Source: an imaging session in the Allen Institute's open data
# Visual cortex keeps seeing while a mouse dozes and its eye drifts

Twice in this hour, a mouse became drowsy with its eye open. Its pupil shrank, slow waves rose in its visual cortex, and its eye crept sideways, the first time by about 18 degrees. After that first episode it woke and ran for most of the next 26 minutes. The same cells were watched throughout, and some stimuli were shown in both states.

The drowsy cortex still reported the direction of a moving grating on four trials out of five. But the drifting eye had carried the cells' receptive fields to another part of the screen. In the running mouse, too, a few degrees of gaze changed the cortical response to a film far more than half an hour of elapsed time did. Part of what could pass for an unreliable cortex was a cortex looking somewhere else.

## The circuit and the experiment

The cells are excitatory neurons of primary visual cortex (V1), 242 to 322 µm below the surface. That depth corresponds to lower layer 2/3 and probably the top of layer 4, where signals from the thalamus are recombined before they pass to other cortical areas. Each cell responds to a small region of the visual field, its receptive field. Local inhibitory cells, and inputs that signal arousal and movement, set how strongly it responds.

The mouse was a four-month-old female, head-fixed, free to run and given no task. Her excitatory cells made the calcium indicator GCaMP6s, and six planes were each imaged six times a second. The 1,903 cell outlines came to 1,378 cells once repeat sightings across planes were merged. The microscope also recorded the neuropil, the mesh of axons and dendrites between cell bodies, which reports pooled local activity. Response sizes below are percentage changes in fluorescence.

The screen showed drifting gratings, either in a patch or across the whole screen, as well as small flashed squares, photographs, a two-minute film and five minutes of blank grey. Angles assume the usual size of about 9 degrees for the squares, and eye position was calibrated against the cells' own receptive fields.

The basic properties were those expected of V1. Gratings drew tuned responses from 43% of cells. A typical cell tuned to the patch gave almost nothing at right angles to its best direction, and a fifth of its best response to the opposite direction. The squares revealed receptive fields in 24% of cells, in an orderly map across the tissue. The film reached the most cells: 89% responded repeatably, though usually weakly, or 71% on a stricter measure of activity.

## Slow waves fill the drowsy cortex

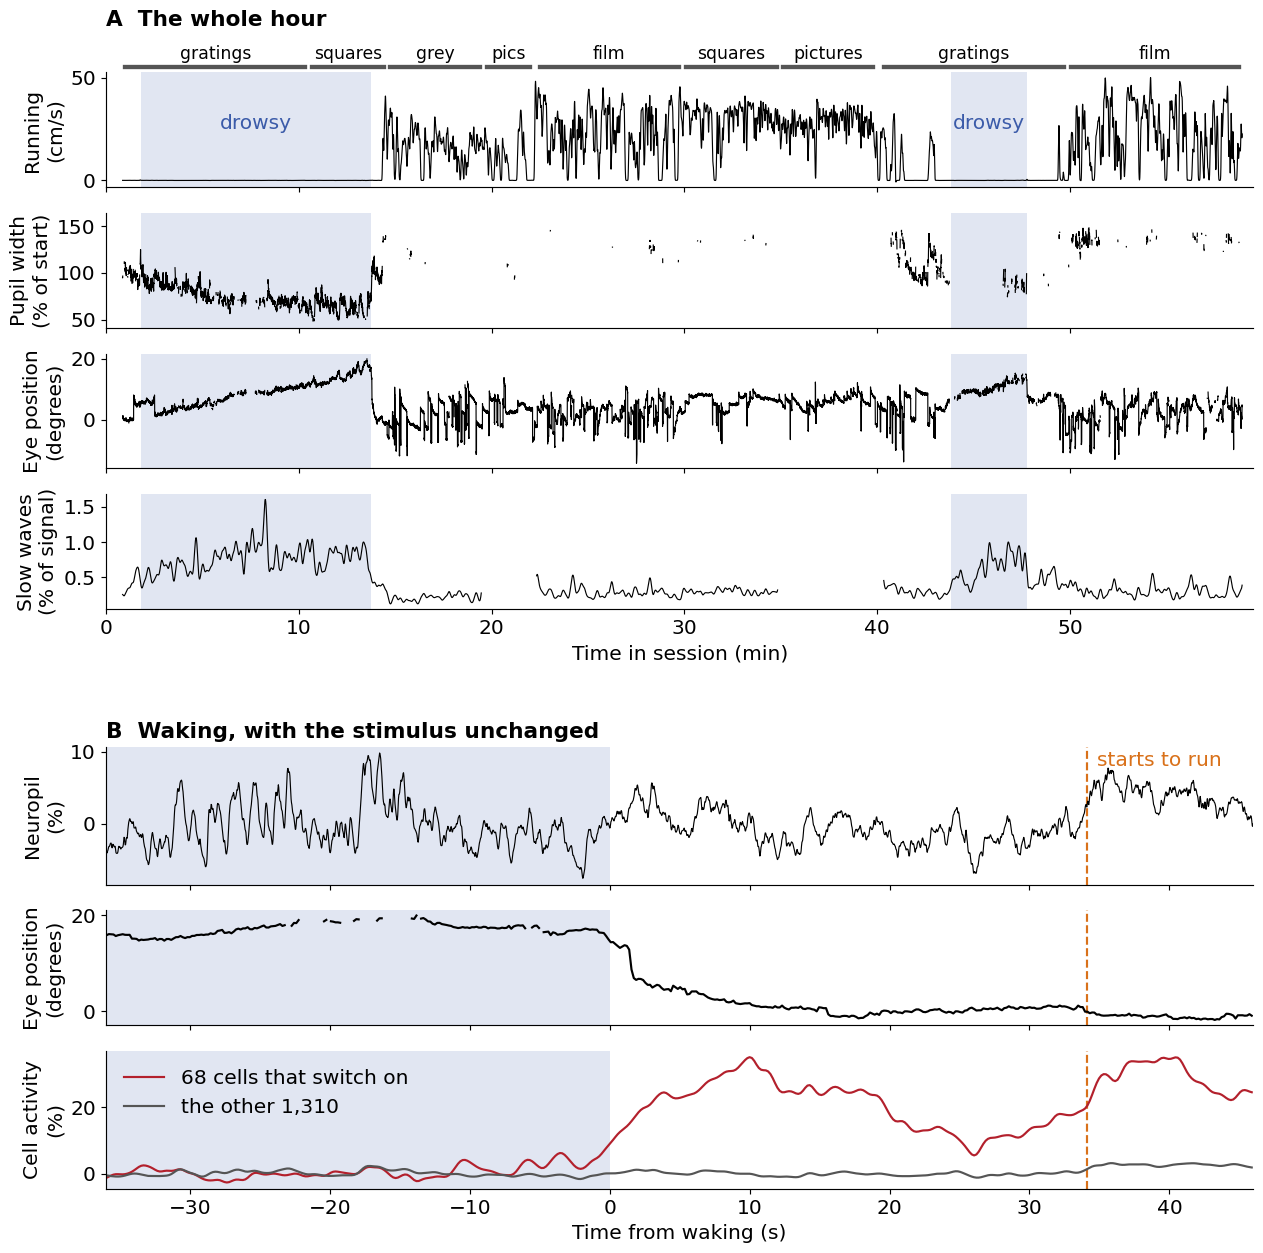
The mouse did not run for the first 14 minutes. Her pupil narrowed by a third. For 11 minutes no saccade, or rapid eye movement, was detected, whereas she later made 6.5 a minute. Meanwhile the neuropil began to swing irregularly up and down at about 1 to 3 cycles a second. (The wave trace in the figure omits the photographs, whose rapid flashing drives the same frequencies.)

The flashed squares allow a fair comparison, because they were shown in three states. The waves measured 0.81% of the neuropil signal in drowsiness, 0.40% in the half minute when the mouse had woken but was still sitting, and 0.30% when she ran. Abrupt surges, rises of at least 3% in a fifth of a second, came 32, 4 and 1.4 times a minute in the same three states. Most of the change therefore needed no running. Whenever the mouse was still, larger waves went with a smaller pupil (correlation −0.73). A second, four-minute episode began near minute 44, with the same waves and the same direction of eye drift. Stimuli influenced when a surge came, but surges also arose in the blank gaps between gratings.

Cell bodies joined in loosely. About 19% of cells seemed to rise consistently with the surges, but only 2% did if the surrounding neuropil was subtracted in full. Large calcium transients in cell bodies survived that subtraction. They began twice as often as usual during a surge and less than half as often just before one, although an average surge brought one in only two or three cells.

The average correlation between two cells was only 0.019 in drowsiness and 0.013 in running, and both fell to 0.001 with full neuropil subtraction. The strongest shared pattern explained 1.8% of the cells' variance in drowsiness and 0.8% in running. Cells that preferred the same orientation were scarcely more correlated than cells with orthogonal preferences (0.026 against 0.024). The waves look like a broad, shared input, with little sign of distinct teams of similarly tuned cells.

Other work shows that head-fixed mice often fall asleep during imaging and can do so with their eyes open (Turner and colleagues, 2020, eLife). Slow waves generally appear when arousal signals such as acetylcholine and noradrenaline decline, letting cortex alternate between activity and silence. That is the likely mechanism here. Without electrical recordings from brain and muscle, light sleep cannot be told from deep drowsiness.

## Waking switches on a small minority of cells

The first episode ended while the squares were still flashing. The pupil widened and the eye swung back, and 34 seconds later the mouse began to run. In that interval, 68 cells, 5% of the population, exceeded by a clear margin their activity in any equal stretch of the preceding three minutes. Drowsy stretches of the same length produced between 4 and 41 such cells. The 68, picked for this rise, went from an average of 0.7% above baseline to 20%, while the other 1,310 slipped from 0.5% to zero.

Activity stayed concentrated in the alert animal. The busiest twentieth of cells produced 11% of the inferred firing during the drowsy squares, and 21% during the later squares, when the mouse was running.

The waking cells were scattered through the volume. As a group they responded to the grating patch less than half as strongly as other cells, but they were twice as likely to have a receptive field for the squares (46% against 23%). At the second waking, which happened during full-screen gratings, about 13% of them switched on again. Only 1% of other cells did, or 4% of cells matched for overall activity. They therefore have a real but partial tendency to respond to waking, and are not a fixed set of arousal detectors. A plausible guess is that arousal lifts cells already near threshold, and the stimulus on the screen helps decide which those are.

## Receptive fields travel with the eye

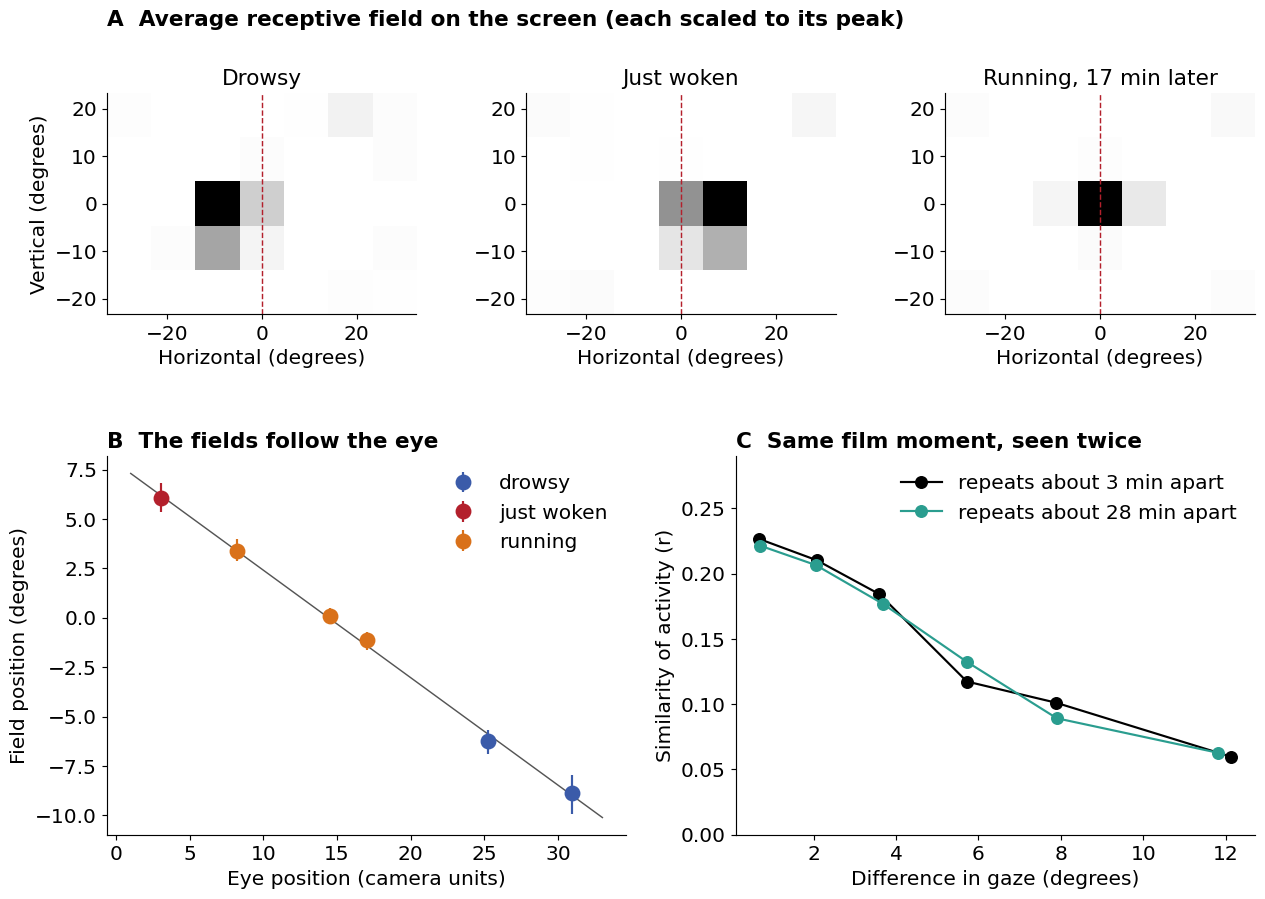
The drift was no fault of the eye camera, because the cells registered it. Between the end of the drowsy period and the 45 seconds after waking, their receptive fields moved about 15 degrees horizontally across the screen. That is more than one and a half squares, for cells whose response came mostly from a single square. Of 77 cells with a clear field in both drowsiness and later running, 59 had moved by exactly one square in the same direction. Ninety percent kept their preference for light or dark.

Eye position accounted for nearly all of this horizontal movement. Across six sets of trials, spanning drowsiness, waking and running, field position and eye position fell on one straight line (correlation stronger than 0.99). The fields shifted with gaze within the running period too, so drowsiness needs no separate explanation. Because the eye's angle was calibrated from the fields, this shows that the two moved in proportion, not that they moved by equal amounts. A smaller vertical offset, roughly 3 degrees between the early and late maps, remains unexplained.

The mechanism is simple: V1 is wired to positions on the retina, and the retina had turned. Why the eye drifted is less certain. One guess is that the eye muscles slackened, letting it slide towards a resting position. Either way, a drowsy animal and an alert one can receive different retinal images from an identical screen.

## Direction signals survive drowsiness, and running amplifies responses

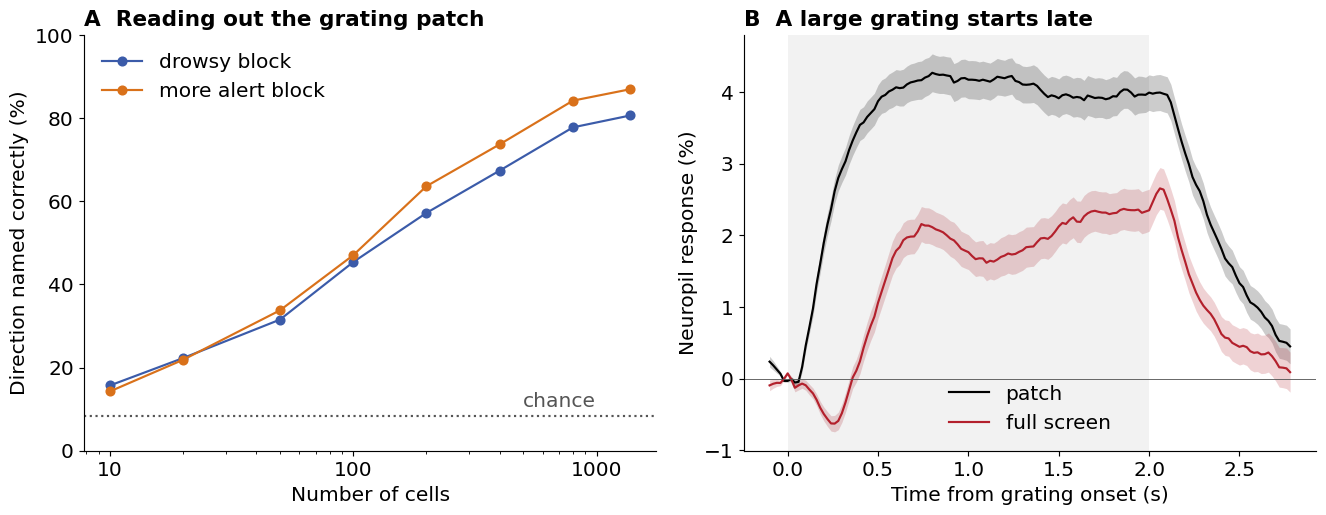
The grating patch was shown once in deep drowsiness and once, 35 minutes later, when the mouse was more alert. In that later block she ran on a quarter of the trials and was growing drowsy again in the last quarter. Tuned cells responded to their best grating with 16% in the drowsy block and 21% in the later one. On single trials not used to train the readout, the population identified which of 12 directions was shown 81% of the time in drowsiness and 87% in the later block. Chance is 8%, and the gap between the blocks is within sampling error. A readout trained only on the later block scored 84% on drowsy trials, so the code itself was largely preserved. Drowsy trials did make poorer training material: trained and tested within one block, the scores were 68% and 82%.

This information was spread thinly. Twenty random cells gave 22% correct, 100 cells gave 46%, and 400 gave 71%.

The size of the response depended more on running than on waking. Compared with trials when the mouse sat awake, tuned cells responded to their best direction about 15% less in drowsiness, and about 40% more on the 22 running trials. The first half second of the response was no smaller in drowsiness than in awake sitting.

Brief stimuli also drove cells best during running. The squares, each lasting 0.3 seconds, revealed fields in 9% of cells during drowsiness, against 16 to 18% for an equal number of flashes during running. Allowing for the displaced fields, the drowsy response was 60 to 80% of the running one, depending on the state in which cells were picked. That is no worse than the 60% for gratings. Some of the loss could be optical, since the drowsy pupil was about half its running width and the eyelids were partly lowered. Photographs, equally brief, were shown while the awake mouse alternately ran and stopped. With gaze in a similar range, running multiplied the response to a cell's best photograph by about 1.9. Identification among 12 photographs rose from 59% to 88%.

Running is well known to amplify visual responses in mouse V1, although the interneuron circuit responsible is debated (Pakan and colleagues, 2016, eLife). A plausible reading is that a cell's wiring fixes which direction it prefers, while state mainly scales its output. A grating's direction is also the same wherever the field lands within it, which would protect that signal from the drifting eye.

## A large grating holds the circuit back for a quarter of a second

Enlarging the grating to fill the screen halved the average cell's response, from 1.2% to 0.6%. This is the familiar surround suppression, and it varied widely. Among 590 tuned cells, 44% responded at least twice as strongly to the patch, while 24% responded at least twice as strongly to the full screen. There was no trend across the 80 µm of depth.

The timing was more surprising (panel B above). With the patch, the neuropil reached half its early response after 0.19 and 0.26 seconds in the two blocks. With the full screen it took 0.53 and 0.44 seconds. The signal first dipped below its starting level, clearly in the first block and marginally in the second. Cell bodies showed the same lag on average, 0.52 against 0.27 seconds. A cell shown its own best grating was delayed much less, by about 0.1 seconds.

An error in the stimulus clock is unlikely, because both responses began to fall at the same time, about 0.2 seconds after the grating ended. Drowsiness alone does not explain it either, since the patch response was fastest in the drowsy block.

Somatostatin-expressing inhibitory cells prefer large gratings and contribute to surround suppression (Adesnik and colleagues, 2012, Nature). The timing here suggests that a large stimulus recruits an early blanket of inhibition, which only well-driven cells break through quickly. Inhibitory cells were not recorded, and reduced input from the thalamus could also contribute. The mouse was still for nearly all full-screen trials, so the delay may not hold during running.

## Gaze changes the film response far more than time does

The film played eight times, with one showing split between two blocks, mostly while the mouse ran. The population identified which of its 120 seconds was on screen 88% of the time, and 100 random cells managed 44%. A few cells were almost clockwork. One of the most reliable was strongly active for just 2.5 seconds of the film, peaking between 87% and 109% on all eight showings.

Most cells were far more variable, and gaze was one reason (panel C of the receptive-field figure). When the eye pointed within about 1.5 degrees of the same place on two showings, the two patterns of activity across cells correlated at 0.22. At about 8 degrees apart they correlated at 0.09, and beyond 9 degrees at 0.06. The fall was just as steep, from 0.26 to 0.06, when the mouse was running on both occasions and had made no recent saccade. Such mismatches were common: about a third of comparisons differed by 5 degrees or more. Even so, matching gaze raised the average similarity by only about a third. Most of the variability, which includes measurement noise, remained.

Elapsed time did almost nothing. With gaze matched to within 3 degrees, showings about 3 minutes apart correlated at 0.219, and showings 28 minutes apart at 0.215. The second drowsy episode lay between those distant showings and left no evident mark. Running mattered to an intermediate degree, since similarity fell from 0.23 to 0.17 if the mouse ran on only one of the two showings. Running raised activity in 20% of cells and lowered it in 5%. The whole population predicted 58% of the variance in running speed, and 100 cells predicted 25%.

The film also steered the eye. Slow eye movements between saccades repeated from showing to showing (correlation 0.53), presumably a reflex following of image motion.

Behavioural changes can masquerade as drift in a neural code (Sadeh and Clopath, 2022, eLife). Here the likely route is direct: a shift of one receptive-field width gives each cell a different piece of the scene. This says nothing about drift over days.

## Some cells report eye movements on a blank screen

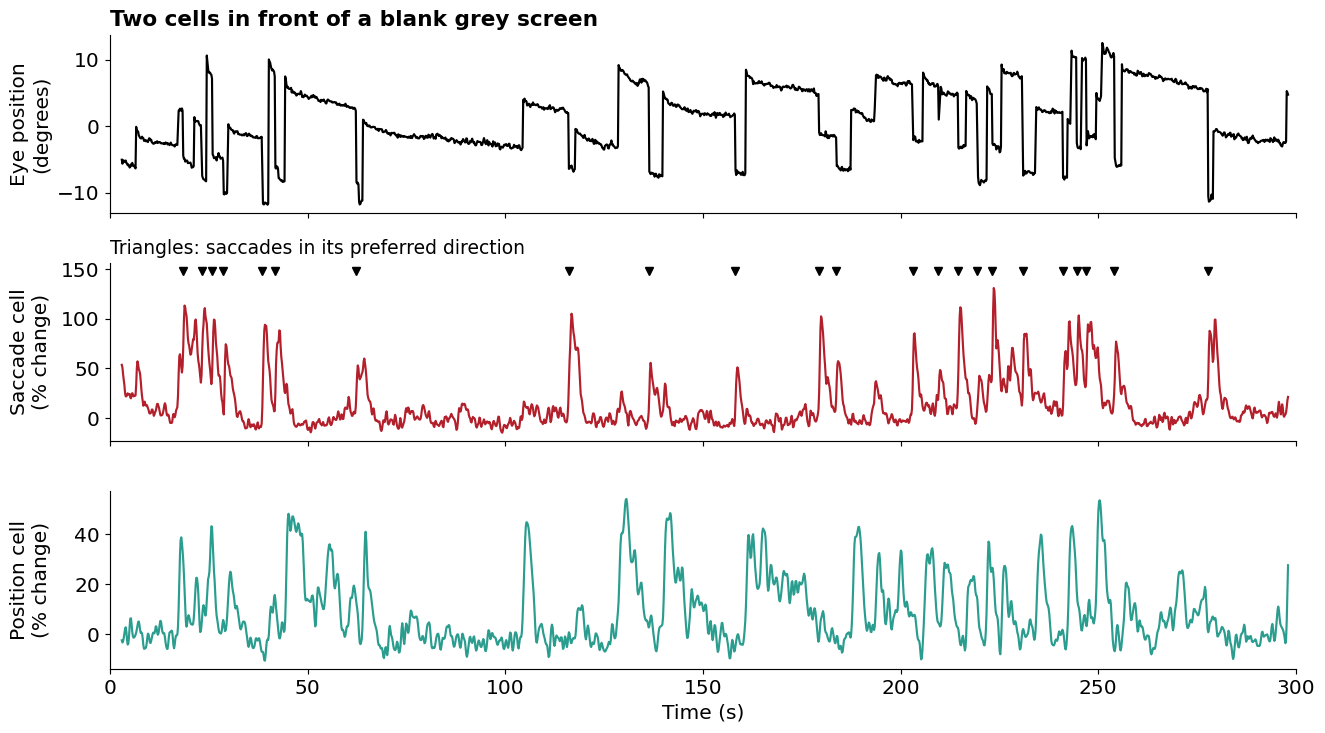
The mouse made 51 usable saccades in front of the grey screen, typically about 10 degrees each. About 8% of cells responded, where chance would give 2%. They were largely specific to direction: 52 responded to one direction, 60 to the other, and only 4 of these to both. The population gave away the direction of 94% of saccades, and 100 random cells gave 72%. A readout trained on saccades made during visual stimuli still scored 88% on the blank screen.

Two cells stood out. One, 258 µm deep, responded to all 23 saccades in one direction, with an average rise of 61% against 3% for the opposite direction. It also responded to 70 of 100 such saccades in the rest of the session. It had no detectable receptive field, and gratings lowered its activity. The other, 242 µm deep, stayed active for many seconds while the eye was held to one side. On the grey screen its activity followed eye position even well away from saccades (correlation 0.64), but for the rest of the session it did not (0.06).

Saccades in one direction nearly always came as the mouse paused, so running speed alone predicted direction as well as the cells did. Their signal nevertheless seems tied to the eye. Later in the session the population still separated the two directions at similar running speeds. The first cell then rose by about 40% after its preferred saccades whether the mouse was slow or fast, but by only 2% after pauses without a saccade. Cells seen in two planes tended to show the same preference in both, which argues against movement of the tissue, though a small contribution remains possible. Activity just before a saccade already predicted its direction 76% of the time. Saccades tended to alternate, so the cells probably carried a trace of the last one, or of the mouse slowing down.

Miura and Scanziani (2022, Nature) showed that V1 receives a direction-specific saccade signal from the pulvinar nucleus of the thalamus, which persists when the retinas are silenced. The first cell fits that pathway well. Their electrodes found responses in about two thirds of neurons, so calcium imaging probably catches only the strongest. The screen here was lit, however, and its edges moved across the retina with each saccade. A visual origin cannot be excluded, especially for the position cell, whose signal vanished once the screen carried patterns.

## How far this reaches

These are observations from one hour in one mouse, with two drowsy episodes and no experimental control of arousal. State was partly tied to stimulus order, and pupil size was rarely measurable during running. Some duplicate cells remain, but a stricter set of 902 non-overlapping cells gave nearly the same fractions, gaze effect and saccade readout. The firmest results are those that repeated within the hour: slow waves accompanied by eye drift, the late response to large gratings, and the dependence of visual responses on gaze. The inhibitory, thalamic and neuromodulatory explanations come from other work or are guesses.

